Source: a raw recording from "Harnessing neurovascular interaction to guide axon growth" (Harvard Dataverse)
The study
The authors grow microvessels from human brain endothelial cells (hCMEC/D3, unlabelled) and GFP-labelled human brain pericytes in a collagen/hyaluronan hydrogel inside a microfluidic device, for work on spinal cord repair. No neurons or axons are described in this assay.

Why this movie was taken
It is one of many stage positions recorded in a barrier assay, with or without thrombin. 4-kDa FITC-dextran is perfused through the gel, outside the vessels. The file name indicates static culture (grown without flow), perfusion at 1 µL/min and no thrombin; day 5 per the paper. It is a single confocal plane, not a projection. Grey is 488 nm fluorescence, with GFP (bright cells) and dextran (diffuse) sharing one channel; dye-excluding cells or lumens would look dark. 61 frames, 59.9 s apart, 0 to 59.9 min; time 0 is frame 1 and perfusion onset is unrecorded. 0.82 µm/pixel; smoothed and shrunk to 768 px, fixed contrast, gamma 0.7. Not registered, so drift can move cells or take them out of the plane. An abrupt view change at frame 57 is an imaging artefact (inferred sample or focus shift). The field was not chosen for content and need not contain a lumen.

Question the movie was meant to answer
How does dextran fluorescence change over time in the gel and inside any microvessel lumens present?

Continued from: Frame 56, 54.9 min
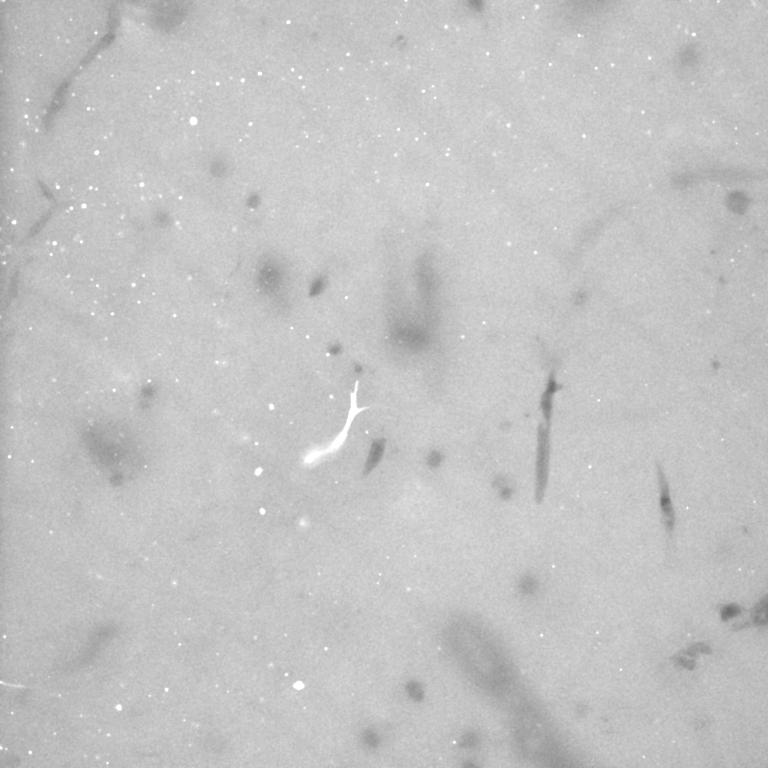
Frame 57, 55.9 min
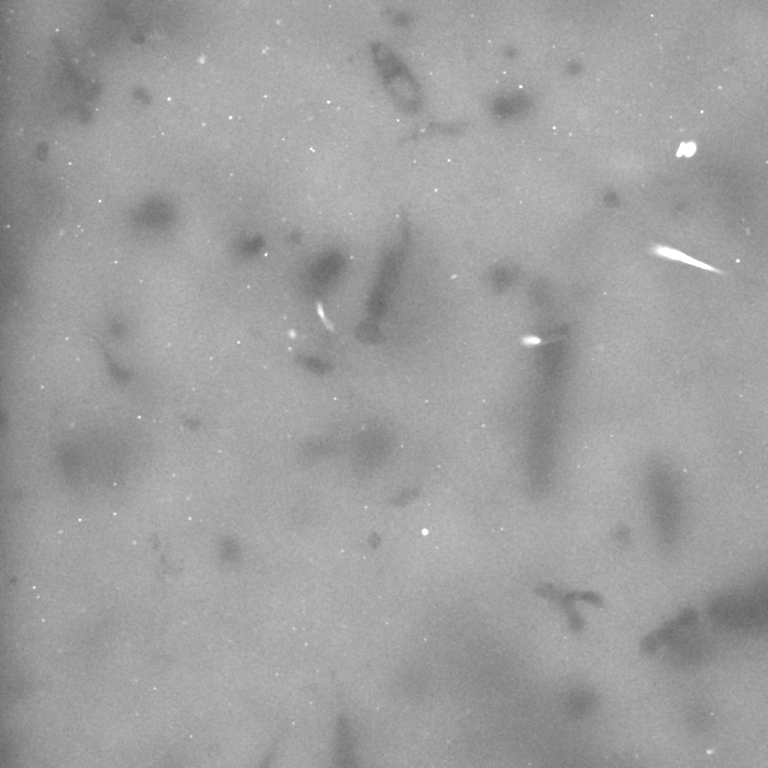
The gel did not lose a large part of its dye in one minute. The sample or focus has jumped to another depth, so the drop in diffuse signal cannot be read as clearance, and the plateau cannot be followed across it. The straight strand and the bipolar unlabelled cell persist as broad shadows in nearly the same places, which fits a mainly axial shift. The forked pericyte is out of the plane, not dead or retracted.

The new plane samples other cells: a tapered pericyte on the far side, a short curved one near mid-field, and another whose bright end overlaps the strand's shadow, though at a different depth, so contact is unproven. Unlabelled cells include one with several arms, as expected of spreading in matrix, and an elongated body with a dark rim and paler interior, possibly a vacuolated cell or a small lumen.

The strand's shadow shows that out-of-plane tissue alters the dye signal here, strengthening the caution about the broad band, now only a vague shadow.

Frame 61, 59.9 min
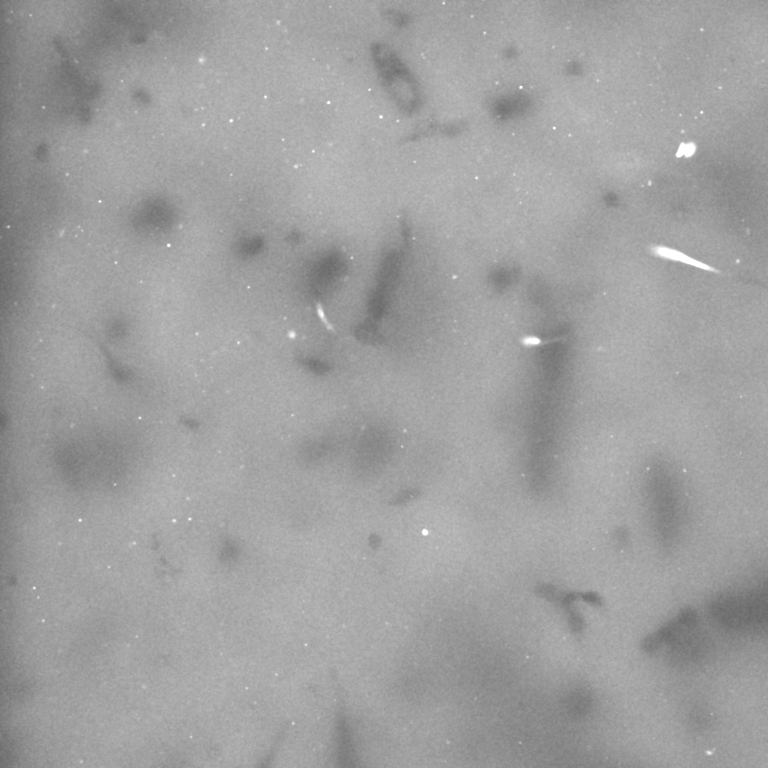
Dextran in the gel stays essentially level at this new depth: over four minutes the diffuse signal changes by about 1% and no front crosses it. This fits gel and supply near balance, as before the jump, although brightness in the two planes cannot be compared directly.

The elongated unlabelled body keeps its dark rim and the rounded compartment at one end, with an interior close to gel brightness. It could be a small lumen already open to dye, a cell curled around gel, or a vacuole under out-of-plane haze. With its loading phase unseen, its permeability cannot be judged.

The tapered and curved pericytes and the many-armed unlabelled cell hold their shape and position, with no visible contraction or retraction. Slight sharpening of dark processes elsewhere is probably residual focal drift. About half of the specks keep their places, and most of those that move still travel away from the side where the early dextran signal was strongest, so slow flow also reaches this depth. The movie therefore ends with a dye-loaded gel and no demonstrated sealed lumen.

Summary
Endothelial cells can form tubes in this gel, pericytes can settle on them, and a tight tube should slow dextran entry. Dextran enters slowly at first, surges between about 2 and 5 min, then slows abruptly and rises steadily, levelling off at about 45 min. The supply is probably on the pericyte-rich side: the gel is brightest there at the start, gains most there as the surge begins, and the far side catches up later. Bright specks, which multiply from roughly 12 min until the dye levels off, also travel mostly away from that side. Cells shift by 1–2 µm during the surge and return as it ends, as a flow pulse in soft gel might cause. Compact unlabelled cells exclude dye throughout, consistent with intact membranes. The broad band shows darker margins around a paler core from about 4 min, suggesting a cell-lined tube. The spindle-shaped pericyte fades between 11 and 35 min while the forked pericyte's body and several unlabelled cells sharpen, so slow focal drift is likelier than retraction. The plane jumps at 55.9 min; the new plane stays level to 59.9 min.

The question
The movie answers this partly. For the gel, the course is clear: dextran fluorescence reaches a little under half of its final level by 6 min, about three quarters by 19 min, and a plateau from about 45 min. The 0, 3, 6, 19, 42.9 and 54.9 min frames show this. The abrupt changes in rate suggest that supply or flow changed, so the curve is not a simple approach to a constant source. Absolute concentration is uncalibrated, and frames from 55.9 min cannot extend the curve. For lumens, the answer is not clear. The broad band's core holds near 86–88% of gel brightness from 4 to 54.9 min, but the coreless waist of the band and some compact dye-excluding cells also hold fixed proportions, so this is no evidence that dye entered. Nor would entry prove a leak: at the 4-kDa dextran permeability reported for cultured hCMEC/D3 layers, about 7 µm per minute [PMC3623852], a tube this size would largely fill within minutes with its cell layer intact. No lumen is confirmed, so permeability cannot be judged.

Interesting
1. Few pericytes lie along the unlabelled cords, and possible contacts at the kinked and straight strands may only be overlap in depth. Pericyte recruitment may be weak here after static culture. Confidence is low from one plane and one field. Z-stacks with endothelial (CD31) and basement-membrane staining, compared with flow-grown devices, would test it.

2. The far-side streak, faint arc and straight strand may be parts of one endothelial cord crossing depths, and the rimmed body seen after the jump may be an early lumen or vacuole. A second recording of the same cells at another depth also shows the arc, and the strand ending in short branches, which supports a cord that extends in depth without proving continuity. Confidence is low to moderate for the cord and low for the lumen. CD31 and F-actin z-stacks would show continuity and cavities, and a dye delivered inside vessels would show whether they are open.

3. The specks may report interstitial flow. They rise about fourfold between 11 and 43 min, about half stay lodged at any time, and the moving ones mostly travel away from the pericyte-rich side, many by roughly 5–20 µm per minute, even after the dye levels off. Lodging is as common away from the kinked strand as beside it, so a link to cell-remodelled matrix is not supported. They could be dye aggregates or other particles. Confidence is moderate to high for the direction and low for their identity. Filtered dextran, inert beads, and imaging with the pump stopped or reversed would test this.

